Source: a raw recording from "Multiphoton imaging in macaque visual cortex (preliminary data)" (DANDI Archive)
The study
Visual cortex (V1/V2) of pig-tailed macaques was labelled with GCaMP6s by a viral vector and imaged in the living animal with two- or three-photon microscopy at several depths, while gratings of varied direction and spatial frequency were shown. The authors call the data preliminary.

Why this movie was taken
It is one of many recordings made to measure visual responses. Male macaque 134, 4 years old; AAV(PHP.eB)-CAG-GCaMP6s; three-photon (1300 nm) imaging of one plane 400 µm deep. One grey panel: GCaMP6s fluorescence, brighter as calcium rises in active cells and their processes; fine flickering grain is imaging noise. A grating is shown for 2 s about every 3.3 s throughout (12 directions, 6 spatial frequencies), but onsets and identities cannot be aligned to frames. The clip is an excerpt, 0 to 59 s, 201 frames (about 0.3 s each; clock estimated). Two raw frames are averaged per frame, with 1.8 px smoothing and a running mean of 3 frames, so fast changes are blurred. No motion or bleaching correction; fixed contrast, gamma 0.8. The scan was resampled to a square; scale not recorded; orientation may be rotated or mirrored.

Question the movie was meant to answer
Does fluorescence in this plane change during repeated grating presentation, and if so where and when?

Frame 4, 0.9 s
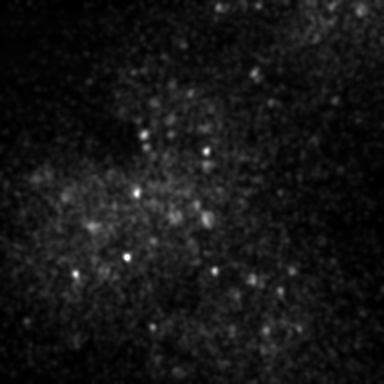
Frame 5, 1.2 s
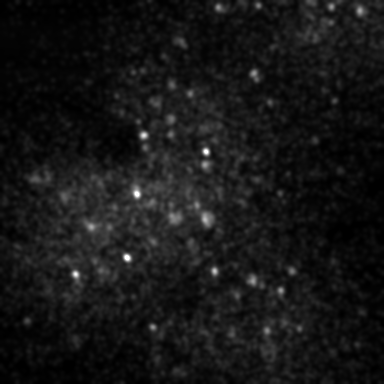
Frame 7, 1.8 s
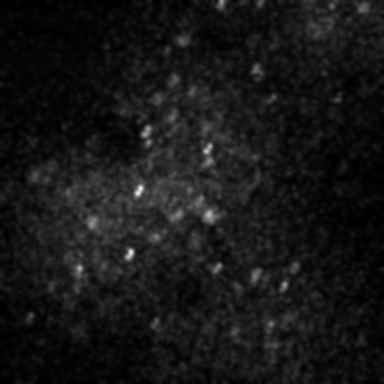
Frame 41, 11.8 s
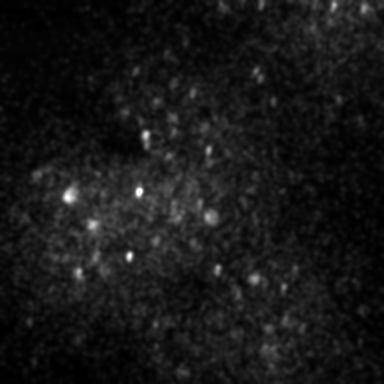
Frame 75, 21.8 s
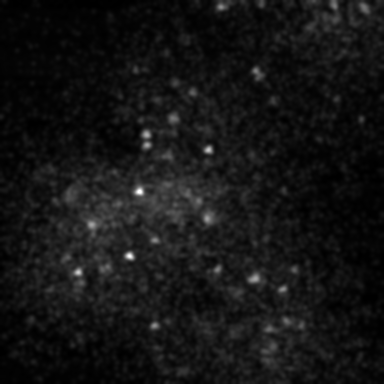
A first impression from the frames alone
Separate neuropil regions brighten with the single strong cell, suggesting a plane-wide activity state. Seen: around 11.8 s the haze is raised in the central patch and also in the separate upper-right and lower-right labelled regions, and it sinks as the left soma decays. The two brightest compact spots show no comparable gain in total light. Established: neuropil pools signal from many axons and dendrites and can be driven by stimuli or by spontaneous cortical states. Inference: the cell fired inside a shared input volley. A purely local recurrent event would not be expected to reach all the regions. If grating-driven, broad neuropil with one strongly responding soma would mean dense input but sparse output in this plane.

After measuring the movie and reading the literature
Background glow rises with one monkey neuron
In this monkey visual cortex plane the diffuse glow around cells really did rise once in four labelled patches as one cell flared, but whether a grating or a spontaneous state caused it is untested, and other surges in this and sister movies mostly involve different patches.

What could not be tested comes first. Whether this surge was caused by a grating or arose spontaneously is unknown: there is no stimulus alignment, no repeat and no EEG or eye record, and the rhythm test is negative in this clip (p=0.17).

What is seen: at about 12 s one cell on the left flares roughly sevenfold, and the diffuse glow of unresolved axons and dendrites rises in 4 of 4 labelled regions by 26-39% above the display floor, all peaking at frames 40-41, with the soma at 41. It is one event, and the only window in the clip with all four rising strongly.

Artefact is unlikely but not every check was clean. Dark areas rise by a similar fraction of a very small signal, although the extreme corner does not move. Of 64 other compact bodies 44 rise, summed +13.7%, half of what a gain change predicts. The two brightest spots rise 5% together rather than 27%, only about 2 standard deviations short. Stronger evidence is that another surge raised the upper patch 44% and the lower-right 3%. Motion and a focus proxy predict little of the rise. Smoothing and running averages could make the small haze-before-soma lag, but not a joint rise in distant patches.

The rise does not show a plane-wide activity state. Maps of three surges in this clip are reproducible between halves of the pixels (0.57-0.86), yet differ from one another (-0.14 to 0.27). Over five movies, 21 of 26 pairs of surges have dissimilar maps. In 355, from the same animal, two opposed layouts recur (r=0.89 and 0.65 within, -0.63 to -0.73 between), as an alternating functional map would (inference). Haze surges appear in 5 of 5 other movies, but the grating rhythm is firm in only 2 of 6. Against a purely stimulus account, regions still co-vary outside the event (mean r 0.35), and this surge is unusually wide.

I favour a grating-evoked neuropil response that suited several patches (about 60%) over a spontaneous or state event (about 30%). Dense input with sparse output is possible here, 1 of 43 bodies being strongly active, but in 351 up to 7 of 40 are, and neuropil is not purely input.

The nearest paper I opened, PMC5519560, already measured reliable, coherent grating-driven neuropil with weakly correlated cells in mouse V1. Column-scale grating signals (PMC4956408) and sparse strong firing (PMC5953536) are known in macaque. What is left is a macaque example. No paper on these recordings was found. Aligning the stimulus log and averaging repeats would decide the cause.

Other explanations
1. Spontaneous or brain-state event shared by the plane: about 30%. For: it is the one window of the clip in which all four regions rise strongly; off-event regions correlate (mean r 0.35; circular-shift 99th percentile 0.15); grating rhythm absent here. Against: 2 of the 3 mapped surges in this clip are patchy. A shared stimulus would give the same correlation, so the two cannot be separated.
2. Laser or detector gain change: about 4%. For: dark areas rise by a similar fraction; spot 137 uncorrected +19%, spot 93 +34%; bodies summed +13.7%, half of the 27% a gain change predicts. Against: two brightest spots +10 observed against +52 predicted (window sd 18), five spots +30 against +106 (sd 31), each only 2.2-2.5 sd short; spot 128 -7%, spot 206 -20%; surge at frame 6 raises upper 44% but LR 3%, though that is a different surge. True detector zero unknown.
3. Monitor light leak: about 1%. An additive leak would lift the extreme corner, which does not move.
4. Motion or focus: about 3%. Shift regression and the focus proxy explain little; the proxy is indirect.
5. Out-of-focus or scattered light from the soma: about 2%. Cannot explain +39% far away at UR.

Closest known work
Nearest: PMC5519560 (opened; mouse V1 layer 2/3, two-photon OGB and GCaMP6s, drifting gratings). Same: strong grating-driven neuropil, more reliable than somata; patches coherent (noise correlation about 0.67-0.82) while cell pairs are below 0.1; states that coherent neuropil signal appears filtered out of cell output. Differs: mouse, aligned repeats, distances to about 200 µm. Left as new: only that similar haze surges, with distinct layouts, are visible in macaque V1/V2, including by three-photon at 400 µm.
PMC4956408 (opened, passages only; macaque V1 widefield GCaMP6f). Same: pooled GCaMP responses to gratings in orientation columns. Differs: widefield, not one optical plane.
PMC5953536 (opened, passages only; awake macaque V1 two-photon). Same: about 0.5% of cells respond strongly to an image. Differs: natural images; not neuropil.
PMC7738493 (opened, passages only; macaque V1 two-photon GCaMP6f, gratings). Same: topographic tuning. Differs: neuropil suppressed in cell selection; passages read do not analyse it.
PMC10213453 (opened, passages only; mouse, intravenous AAV). Method only.

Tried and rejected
Gain change (spots and surge maps): disfavoured, not excluded by spots alone. Light leak (corner box). In-plane motion and focus (proxy). Map differences being noise: rejected by split-half test. Locking of this clip to the grating rhythm: not found, although the same test finds it in 351 and 352. Soma-versus-haze lag: unusable.
Processing: averaging two raw frames, 1.8 px smoothing and the 3-frame running mean blur and delay changes, can create a 1-frame lag, and correlate neighbouring pixels and frames; they cannot create a simultaneous rise in patches hundreds of pixels apart. The fixed contrast cannot either, but floor clipping (2-4% of dark pixels) makes dark-area percentages unreliable. Excerpting limits this to 59 s and cannot show how often such surges occur in the 8073-frame recording. This is one plane, not a projection.

